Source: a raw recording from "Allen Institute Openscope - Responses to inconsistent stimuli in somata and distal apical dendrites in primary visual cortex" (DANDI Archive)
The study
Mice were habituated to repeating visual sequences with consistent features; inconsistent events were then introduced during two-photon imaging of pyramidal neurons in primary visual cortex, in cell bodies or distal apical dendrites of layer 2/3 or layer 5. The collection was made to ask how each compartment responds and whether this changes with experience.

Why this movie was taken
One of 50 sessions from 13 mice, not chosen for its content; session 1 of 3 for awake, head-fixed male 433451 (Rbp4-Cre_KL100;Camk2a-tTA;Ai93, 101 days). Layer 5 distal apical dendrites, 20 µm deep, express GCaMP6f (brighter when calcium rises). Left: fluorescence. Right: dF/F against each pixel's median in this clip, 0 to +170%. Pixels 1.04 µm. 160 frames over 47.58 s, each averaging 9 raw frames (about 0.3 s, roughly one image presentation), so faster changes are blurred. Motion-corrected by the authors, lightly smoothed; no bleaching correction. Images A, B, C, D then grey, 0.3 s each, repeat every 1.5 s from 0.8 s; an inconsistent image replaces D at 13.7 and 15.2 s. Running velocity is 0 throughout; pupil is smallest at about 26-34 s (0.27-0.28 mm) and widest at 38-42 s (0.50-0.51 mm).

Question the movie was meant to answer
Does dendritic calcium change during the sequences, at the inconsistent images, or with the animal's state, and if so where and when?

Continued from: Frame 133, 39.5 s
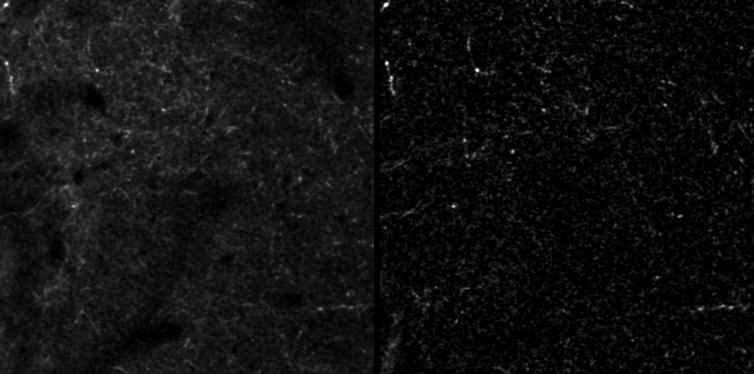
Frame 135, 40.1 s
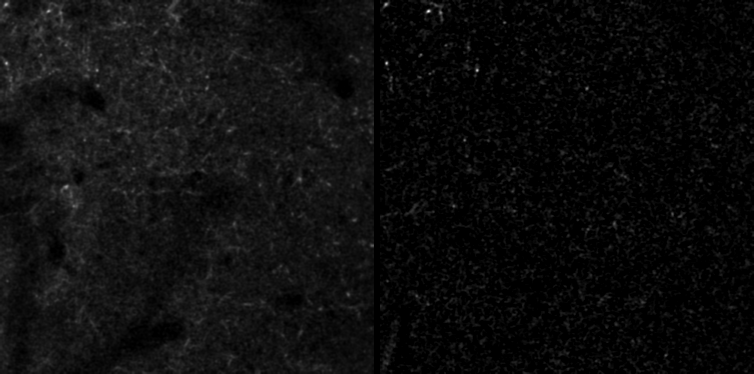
Calcium is falling back across the tufts although the pupil is still wide, after one last brief rise in two left-edge branches. These roughly parallel processes, about 50 µm apart and faint at 39.5 s, brighten together at 39.8 s, around image A's onset, and are almost gone by 40.1 s. They occupy the same places as two left-edge branches that were bright at 38.3-38.6 s, so they probably carry a second short spike, in one tuft or two co-active ones. Their fall within one 0.3 s step is no faster than that of other branches, such as the long lower-left pair between 12.9 and 13.2 s, so clearance alone can explain it. The lower one looks doubled, which may be two neighbouring processes or a small movement.

The lower-right process is nearly clear by 39.8 s, while the left-edge beads and compact upper spot fade more slowly. As the wavy threads disappear, the resting mesh returns to its usual pattern and field-wide dF/F quietens, which strengthens the focus-shift explanation for those threads. By 40.1 s only a new spot and short thread at the upper-left edge are clearly raised, possibly local input, and strong multi-branch spiking has paused.

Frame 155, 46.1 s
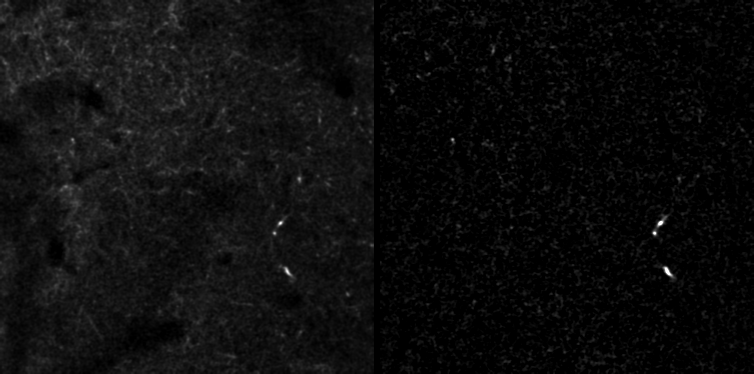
Some of the tufts that joined the great burst fire again while the pupil is at its widest, before the field quietens. At 41.3 s, around the change from grey to image A, a hooked upper-middle branch and several short segments along the top rise together, in the same places and shapes as at 38.0-38.3 s. They fade by 41.9 s while a set of upper-right segments, also part of that burst, peaks. The two sets are probably two or more neurons firing about half a second apart. Their return in the same form shows that these branches were truly spiking and not brought in by a focus shift. It links a second, smaller event to the dilated state, though one dilation remains one episode.

Thin beaded processes, at the left edge, left of centre and at the upper right, stay raised through about 42.2 s; the left-edge one is still visible at 43.1 s. By 43.4-45.2 s almost nothing is active as the pupil narrows.

From 45.5 s, around the change from image D to grey, two short segments about 50 µm apart on the right become bright, peak at 45.8 s and are still intense at 46.1 s. They probably belong to one spiking tuft cut by the plane, since separate local inputs would have to coincide. This onset precedes images A and B, unlike the right-hand event of 34.1 s, so no shared image explains both.

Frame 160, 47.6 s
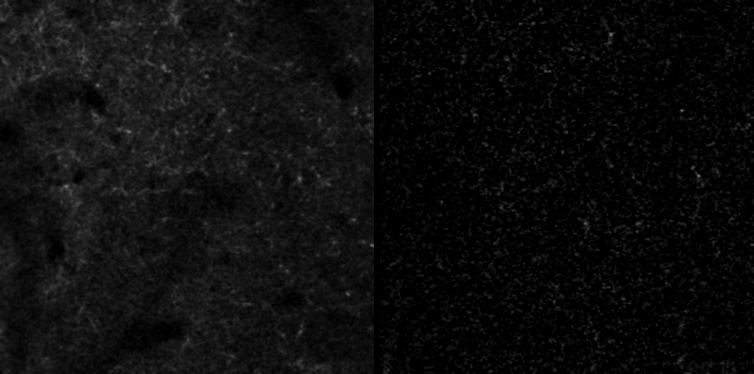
The layer 5 tufts end the clip by clearing one strong local event, passing weaker activity to other branches, then falling almost silent. The two right-hand segments drop steeply together by 46.4 s, supporting a shared source; the upper is nearly gone by 46.7 s, the lower by 47.0 s. An oblique segment about 40 µm beyond the lower one, with another piece below it, brightens only at 46.7 s, around image D, and is fading by 47.0 s. An electrical spike would cross that distance in milliseconds, so this is probably another neuron or a later input.

Around grey onset, several upper-middle spots and a right-hand spot rise, then weaken by 47.3 s. By 47.6 s only faint points remain.

Across the clip, resolved branches fire in brief events in shifting sets without reliable sequence locking or an identifiable inconsistent-image response. Only the diffuse mesh follows the images, by a few percent per cycle. The broadest burst, and a partial repeat of it within about 3 s, came as the pupil reached its widest, but strong diffuse activity also occurred with a small pupil.

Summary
Layer 5 pyramidal neurons send apical tufts into layer 1, where they receive feedback, thalamic and neuromodulatory input. Calcium entering during local synaptic events or spikes brightens GCaMP6f. From a quiet start (0.0 s), activity came as brief events in changing branch sets, most clearing within about 1 s. Widely spaced segments often rose together, as at 2.4, 4.5, 6.6, 12.3 and 25.7 s, suggesting tuft-wide spikes or several co-active neurons. Isolated spots, such as one at 0.6 s, may be local inputs, but in V1 layer 5 tufts branch-specific transients are rare (PMC6974354), so most are probably wider events cut by the thin plane. Activity was sparse at 17-24 s, and brief events continued while the pupil was smallest (26-34 s). The broadest recruitment began with a central fork and its neighbouring segments at 37.4 s, spread across the field at 38.0-38.3 s, and had mostly collapsed by 38.9 s, although the pupil stayed wide. Some of the same branches fired again at 41.3-41.9 s. Scattered events followed until near silence at 47.6 s.

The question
Partly. Resolved branches change in sparse sets across the field, without reliable locking to an image: a right-hand spot pair fired at image B at 2.7, 4.2 and 16.2 s but was silent at most other Bs. The diffuse mesh between branches does follow the sequence, by about 4-5% per cycle, higher around grey and B than around C and A. The change scales with local brightness, so it fits weak calcium in unresolved processes better than stray light from the screen. It is absent from this mouse's clip without image sequences, and is present with a different phase in its third session. Branches rose at 14.1-14.7 s, after the first inconsistent image, but only weakly at 15.3-15.6 s after the second, and the diffuse rise was ordinary or smaller. Two such images cannot exclude a response. The broadest burst (37.4-38.3 s) and its partial repeat (41.3-41.9 s) coincided with dilation. Across this clip, however, activity was only weakly related to pupil size, and an equally large diffuse rise came at 26.0 s with a small pupil. The same mouse's other two sessions show a clearer relation, so arousal is plausible but unproven here. Many trials are needed.

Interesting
1. A central fork and four segments fired together at 4.5-4.8 s and again, in the same places, at 37.4 s, while left-side branches followed different timing. They are probably one neuron's tuft, with the left branches belonging to another. Fairly sure. Test: correlate segments across the whole session, then trace them in a z-stack or sparsely labelled tissue.

2. Recruitment at 37.4-38.3 s was staggered, and at 41.3-41.9 s two of its groups fired again in turn. Successive neurons may be driven by a shared excitability rise, perhaps neuromodulatory, since rapid dilations accompany noradrenergic and longer ones cholinergic axon activity (PMC5105162). Fairly sure of the order, unsure of the cause. Test: align many dilations with activity, image those axons, and block their receptors.

3. A dark, vessel-like band at the lower-left edge filled in at about 14-16, 20-22 and 38-39.5 s, while other large vessels away from the left edge kept their size and the field shifted sideways by less than about 0.3 µm. A vessel narrowing is possible, or a local axial shift, and either can mimic a dendritic signal. Low confidence. Test: label plasma and add a calcium-insensitive structural marker, with fast volume imaging and body video.

